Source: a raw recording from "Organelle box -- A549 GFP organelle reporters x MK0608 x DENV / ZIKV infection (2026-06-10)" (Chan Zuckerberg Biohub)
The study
Live human A549 lung adenocarcinoma cells, each well carrying one GFP organelle marker and one mCherry virus reporter, are imaged with or without dengue or Zika virus, and with MK-0608 (an inhibitor of viral genome replication) or its solvent DMSO.

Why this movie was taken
It is one of 16 fields of well D6 (Zika virus plus 30 µM MK-0608), collected for comparison with Zika plus DMSO and with uninfected cells given either treatment. Fields of one well may overlap and are not independent replicates. Top left: GFP-G3BP1, a stress granule marker. Top right: label-free phase, one plane. Bottom left: mCherry pAL17, a Zika translocation sensor; from general knowledge, such sensors are anchored in the endoplasmic reticulum and move into the nucleus once the viral protease cuts them. Bottom right: merge, GFP green, mCherry magenta. Spinning-disk confocal, 0.352 µm per pixel. Four frames, at 0, 6, 12 and 18 h after the first; filming began a few hours after virus addition, dose not given. GFP is a maximum projection that may not span the whole cell depth. Gamma is 0.7, bright parts can saturate, and bleaching, drift and focus are uncorrected. Cells can move, divide or detach unseen between frames.

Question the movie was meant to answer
With virus and inhibitor both present, do the distributions of G3BP1 and the sensor change over 18 h, and in which cells?

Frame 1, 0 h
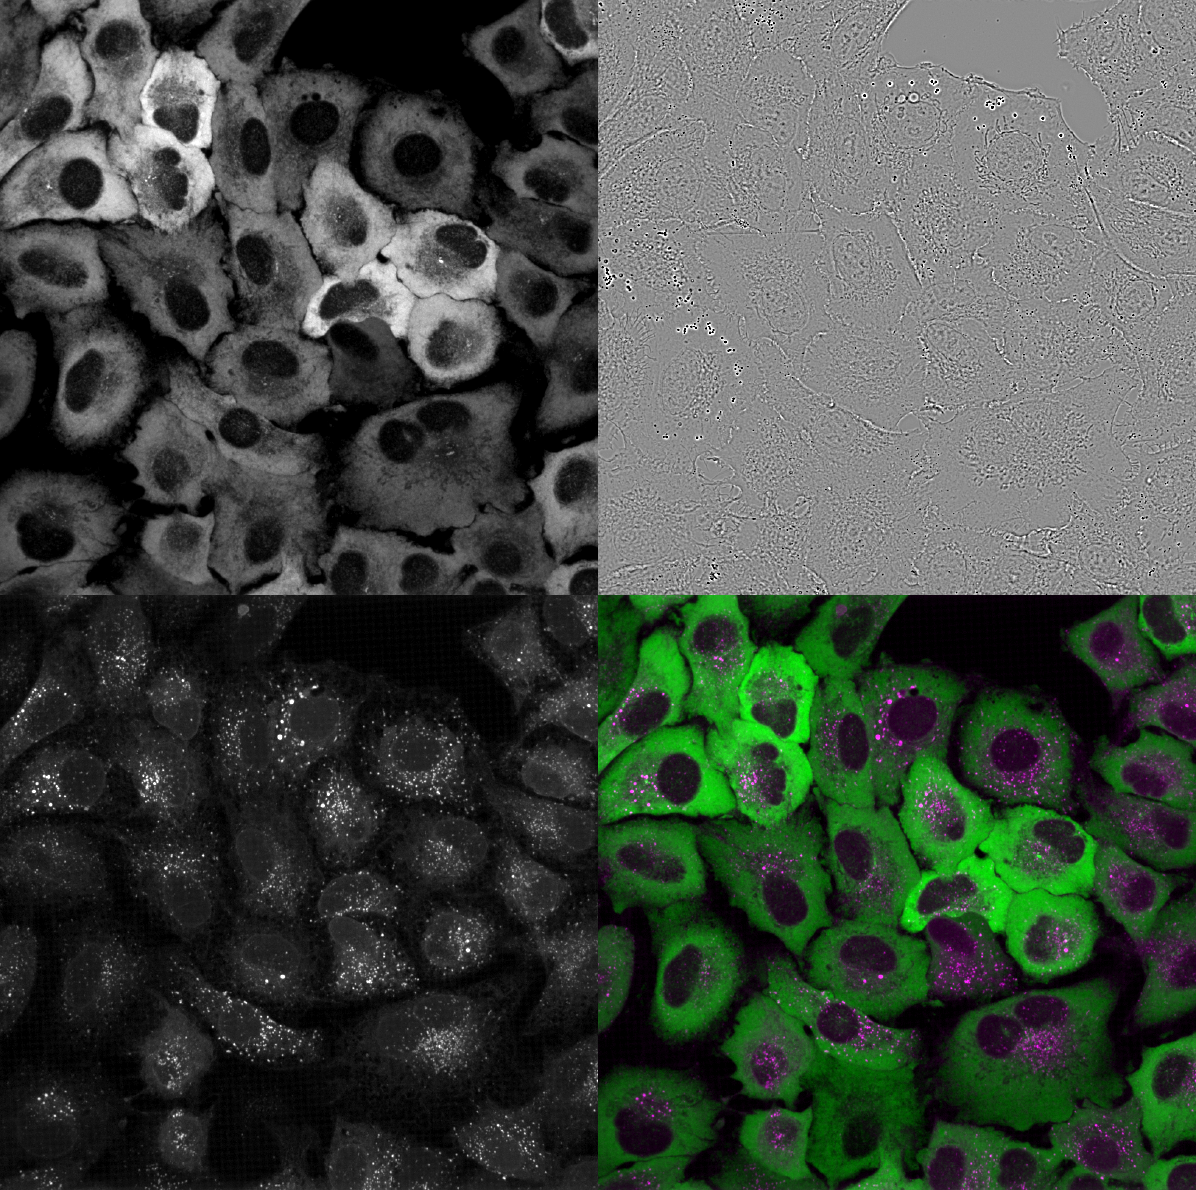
These A549 cells form a nearly confluent epithelial sheet with one open gap, and each cell carries two reporters of infection. G3BP1 is an RNA-binding protein that stays dispersed in the cytosol while translation runs. When translation initiation is blocked, it condenses with stalled mRNAs into stress granules, a response that flaviviruses dampen (PMC6613768). The sensor should stay tethered to the ER until Zika's NS2B-NS3 protease frees its mCherry part to enter the nucleus. MK-0608, a nucleoside analogue, blocks the viral polymerase, so incoming genomes might still be translated but should be little amplified, and little protease should build up.

At this point most cells look unstressed: G3BP1 fills the cytoplasm smoothly and is largely excluded from nuclei, at levels that differ between neighbours, probably reflecting expression. A few cells have tiny bright specks near the nucleus; uninfected cells have them too, so they are no stress granule response. The sensor forms a weak cytoplasmic haze and in many cells a thin outline of the nucleus, as expected for ER and nuclear envelope. Its brightest signal is in perinuclear puncta, probably mCherry accumulating in lysosomes, since it resists acid and degradation. The weak signal over nuclei is about as strong as over the surrounding cytoplasm, as in uninfected cells, so no cleavage is evident. One large cell is binucleate. Which cells took up virus cannot be told.

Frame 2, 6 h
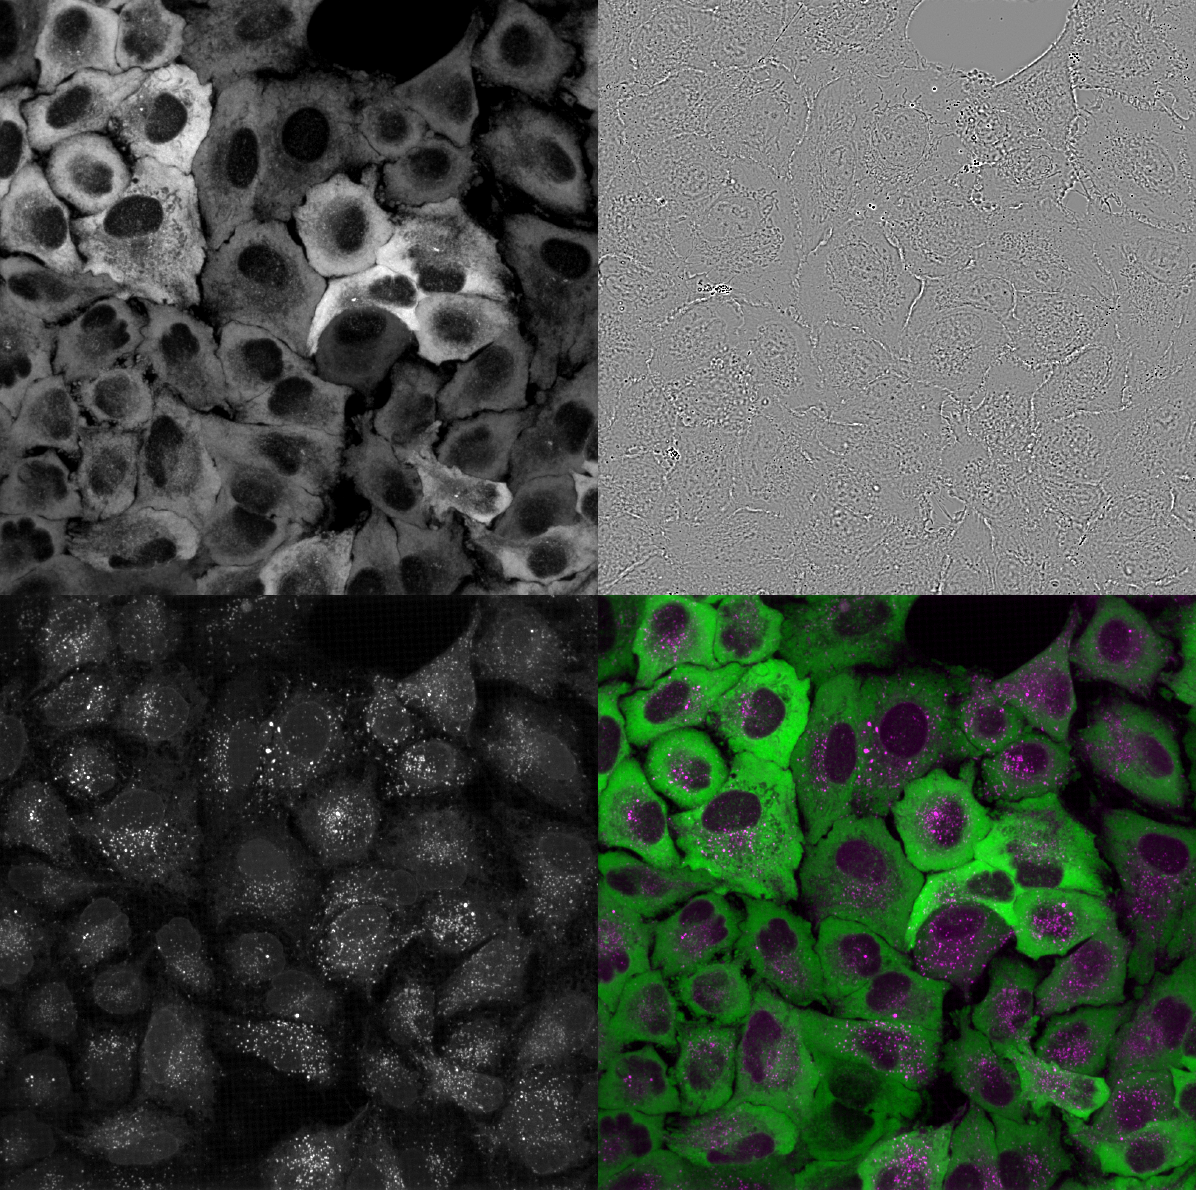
The sheet is becoming more crowded without mounting a stress response. Smaller cells now pack the lower half, and cells have advanced into the open gap, narrowing it. Division and migration could both contribute, but no mitosis is caught and six hours are unseen. Several of the lower cells have lobed or indented nuclei, which also occur in uninfected A549 sheets. The large binucleate cell is no longer recognisable where it lay; it may have moved, divided or detached.

G3BP1 stays dispersed in the cytoplasm, so there is no sign of a widespread translation block. A few cells carry one or two bright specks; one in the strongly expressing cluster seems to have kept its speck since 0 h, more like a stable aggregate than a stress granule wave. The mottling in one flat cell probably reflects organelles excluding G3BP1.

The sensor remains mostly in perinuclear puncta and ER haze. In a minority of cells the nucleus already stands slightly above the surrounding cytoplasm, but none fills strongly. In Zika-infected cells given DMSO, nuclear filling is further advanced at this time and the first cells have G3BP1 foci, which fits the inhibitor holding protease levels down here.

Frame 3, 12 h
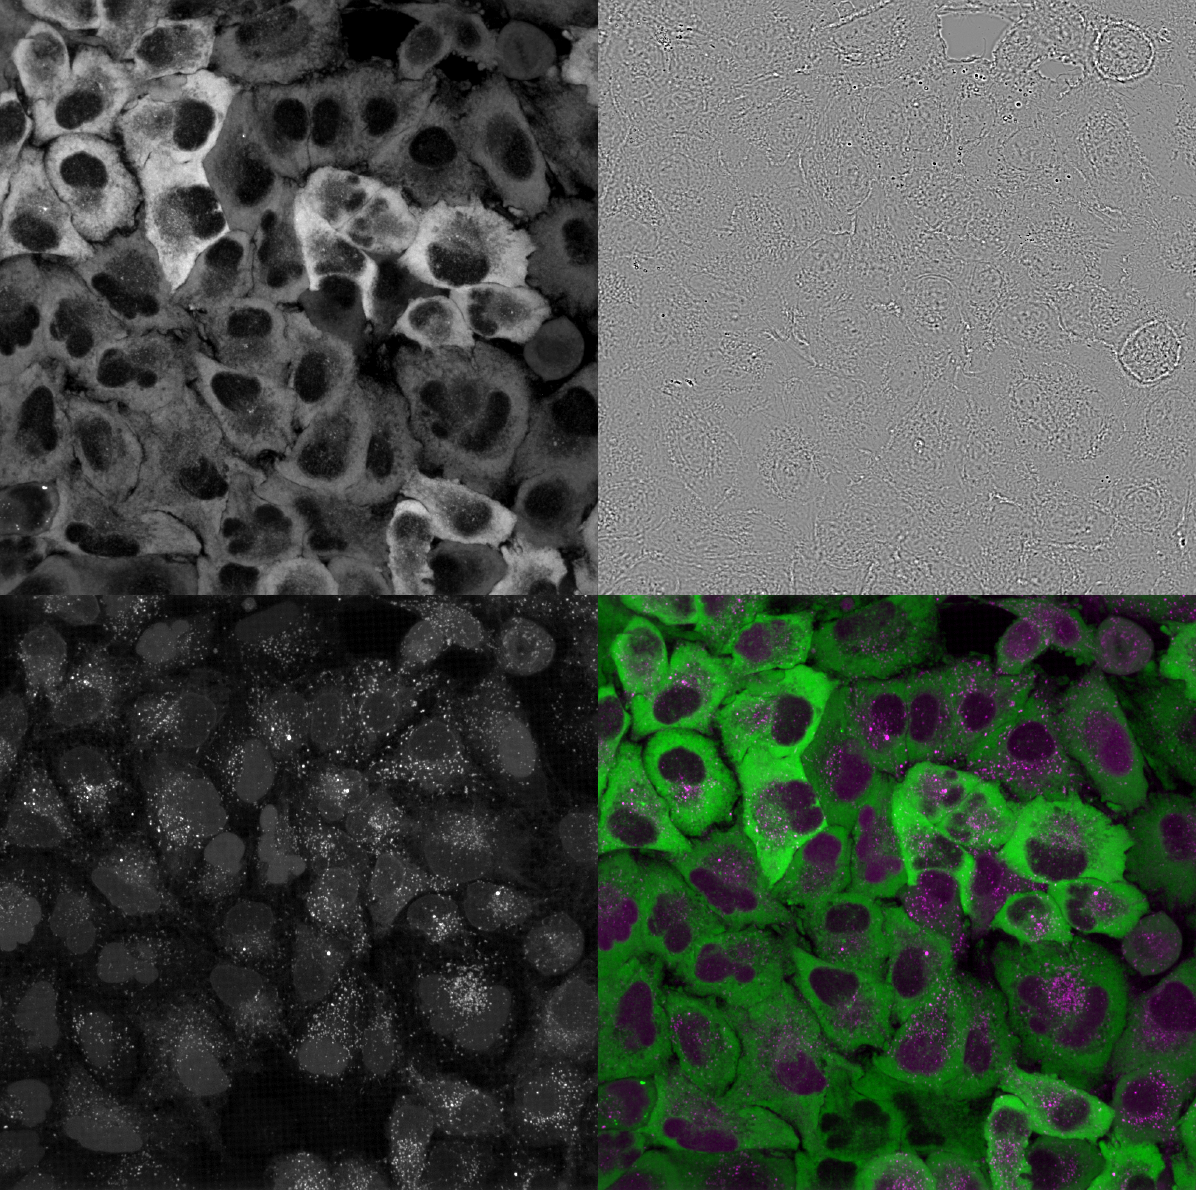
The sensor is now leaving the ER for the nucleus in many cells, while G3BP1 is still dispersed in nearly all of them. Nuclei fill evenly with mCherry, and many of these cells have lost the cytoplasmic haze and nuclear outline of the tethered sensor. A typical nucleus is about 1.5 times as bright as its surroundings, against about 1.0 in uninfected cells with or without MK-0608, so leak or drug alone explains this poorly. Viral protease is probably active despite the inhibitor, though less than in Zika cells given DMSO, where ratios are higher and many cells already have G3BP1 foci. Dimmer puncta are less telling, since they also dim in uninfected wells. One dull cell at the edge of the field has several bright G3BP1 spots, possibly an early response.

Lobed nuclei are common, but lobing also occurs in uninfected wells and does not identify infection. In one large cell, nuclear lobes or several nuclei curve around a cluster of sensor puncta. Zika replication vesicles gather beside the nucleus in A549 cells (PMC13288479) and could indent it, but failed division is also possible.

The sheet keeps proliferating. One of two rounded cells is in metaphase: a narrow chromosome plate excludes both G3BP1 and sensor. The other lacks a clear nucleus or plate, so its state is uncertain. Two weakly expressing cells now lie where there was one, probably after a division. Neighbours have nearly closed the gap.

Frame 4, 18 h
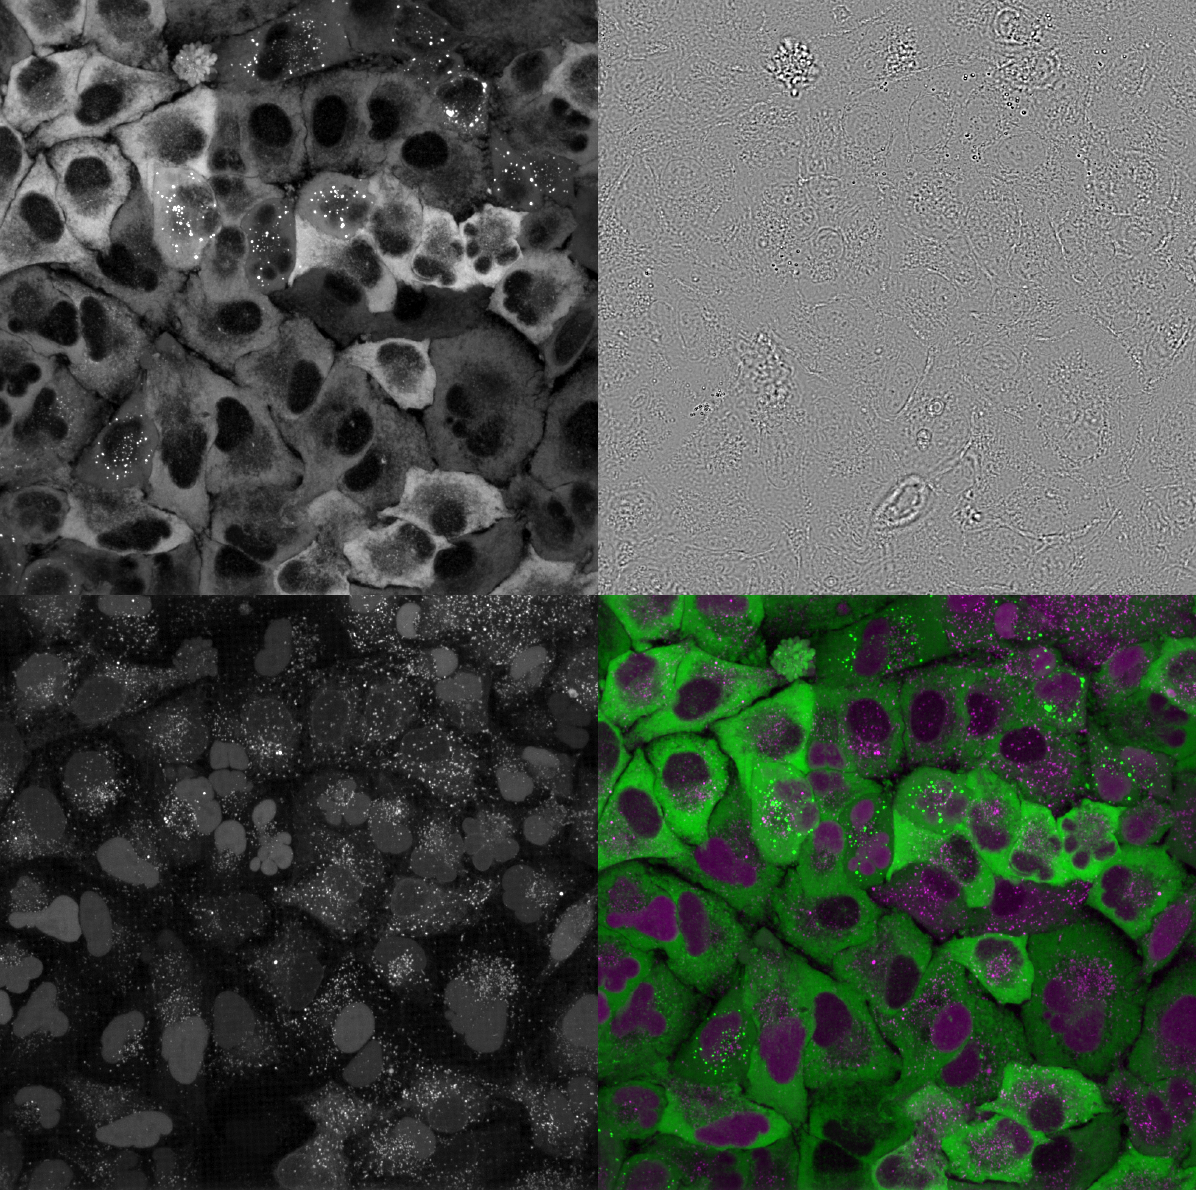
A scattered minority of cells now mount a G3BP1 response: in about ten, singly or in small groups, G3BP1 has condensed into many round cytoplasmic foci. The cytosol between foci is dull and even, as expected if G3BP1 moved from the dispersed pool, while adjacent neighbours stay smooth, so the trigger acts cell by cell. Uninfected cells given MK-0608 or DMSO show no such foci at this time, so the drug alone is an unlikely cause, whereas Zika cells given DMSO show them in more cells. Viral double-stranded RNA is a likely trigger. It could activate PKR and stall initiation, giving stress granules. It could instead activate RNase L, which in A549 cells makes small, round G3BP1 bodies distinct from stress granules (PMC7008361). G3BP1 alone cannot separate these.

The sensor has moved further into nuclei, which are now typically about twice as bright as their surroundings, against about 1.0 in uninfected wells. The link to foci runs one way. In the focus-bearing cells whose nuclei can be matched, mCherry fills the nucleus, and cells that keep a clear nuclear outline of tethered sensor have no such foci. Yet many equally bright nuclei lie in cells with dispersed G3BP1, including the large cell with curved nuclei. Viral protease activity therefore probably accompanies the response but does not suffice for it.

A blebbed, rounded cell is probably dying. The earlier rounded cells are no longer recognisable, their fate unseen, and the gap has closed.

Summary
G3BP1 disperses through the cytosol while translation runs and condenses when initiation stalls. The sensor's mCherry should leave the ER for the nucleus after Zika protease cuts it, and MK-0608 should limit protease by blocking genome amplification. At 0 h, G3BP1 was smooth apart from isolated specks, and the sensor lay in perinuclear puncta, ER haze and nuclear outlines. By 6 h, cells had crowded and moved into the open gap, and a minority of nuclei stood slightly above their surroundings. By 12 h, many nuclei held smooth mCherry while G3BP1 remained dispersed in nearly all cells. One cell was in metaphase, and a weakly expressing cell had probably divided. By 18 h, the gap had closed, nuclear mCherry was stronger, and about ten cells had many G3BP1 foci beside unaffected neighbours. One blebbed cell was probably dying. Sensor release thus preceded foci at the population level. Uninfected wells showed neither change, so both probably reflect viral activity that MK-0608 delays or weakens but does not abolish.

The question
Yes, both distributions change. The sensor changes widely: the typical nucleus goes from about 1.1 times its surroundings at 0 h to about 1.5 at 12 h and 2 at 18 h, against about 1.0 throughout in uninfected cells with either treatment. G3BP1 changes in a scattered minority, almost entirely between 12 and 18 h. Focus-bearing cells have mCherry-filled nuclei where these can be matched, but many cells with filled nuclei lack foci. In two Zika-DMSO fields, foci appeared by 6 h and were widespread by 12 h, with brighter nuclei, so foci arise later and in fewer cells with the inhibitor. A second inhibitor field also gained foci mainly by 18 h. Each condition here is one well, infection was not stained, and six-hour gaps prevent reliable tracking. In Vero cells, this compound's half-inhibitory concentrations against Zika were in the range of about 5 to 15 µM (PMC4862633), so incomplete block at 30 µM is plausible.

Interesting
1. G3BP1 foci affect single cells among smooth neighbours, and only a subset of those with released sensor. Differences in viral RNA or in PKR or RNase L activity could set the threshold. The heterogeneity is clear, but the foci's identity is uncertain. Test for eIF3, PABP, poly(A) RNA and cycloheximide sensitivity, then knock out PKR or RNase L, with imaging every few minutes.

2. Sensor release continues despite MK-0608. Protease made from incoming genomes or from residual replication could explain it. Infection dependence is fairly certain, the source is not. Test viral RNA and NS3 over time across inhibitor doses, with an uncleavable sensor and a protease inhibitor. Dimming puncta add little, because they dim in uninfected wells too.

3. Lobed nuclei are common by 12 to 18 h, and one large cell's nuclei curve around sensor puncta. Uninfected sheets also have many lobed nuclei, so crowding, failed division or the cell line's own variability could suffice. My confidence in a viral cause is low. Stain NS3, double-stranded RNA and lamin, and score nuclear shape blind across all wells.

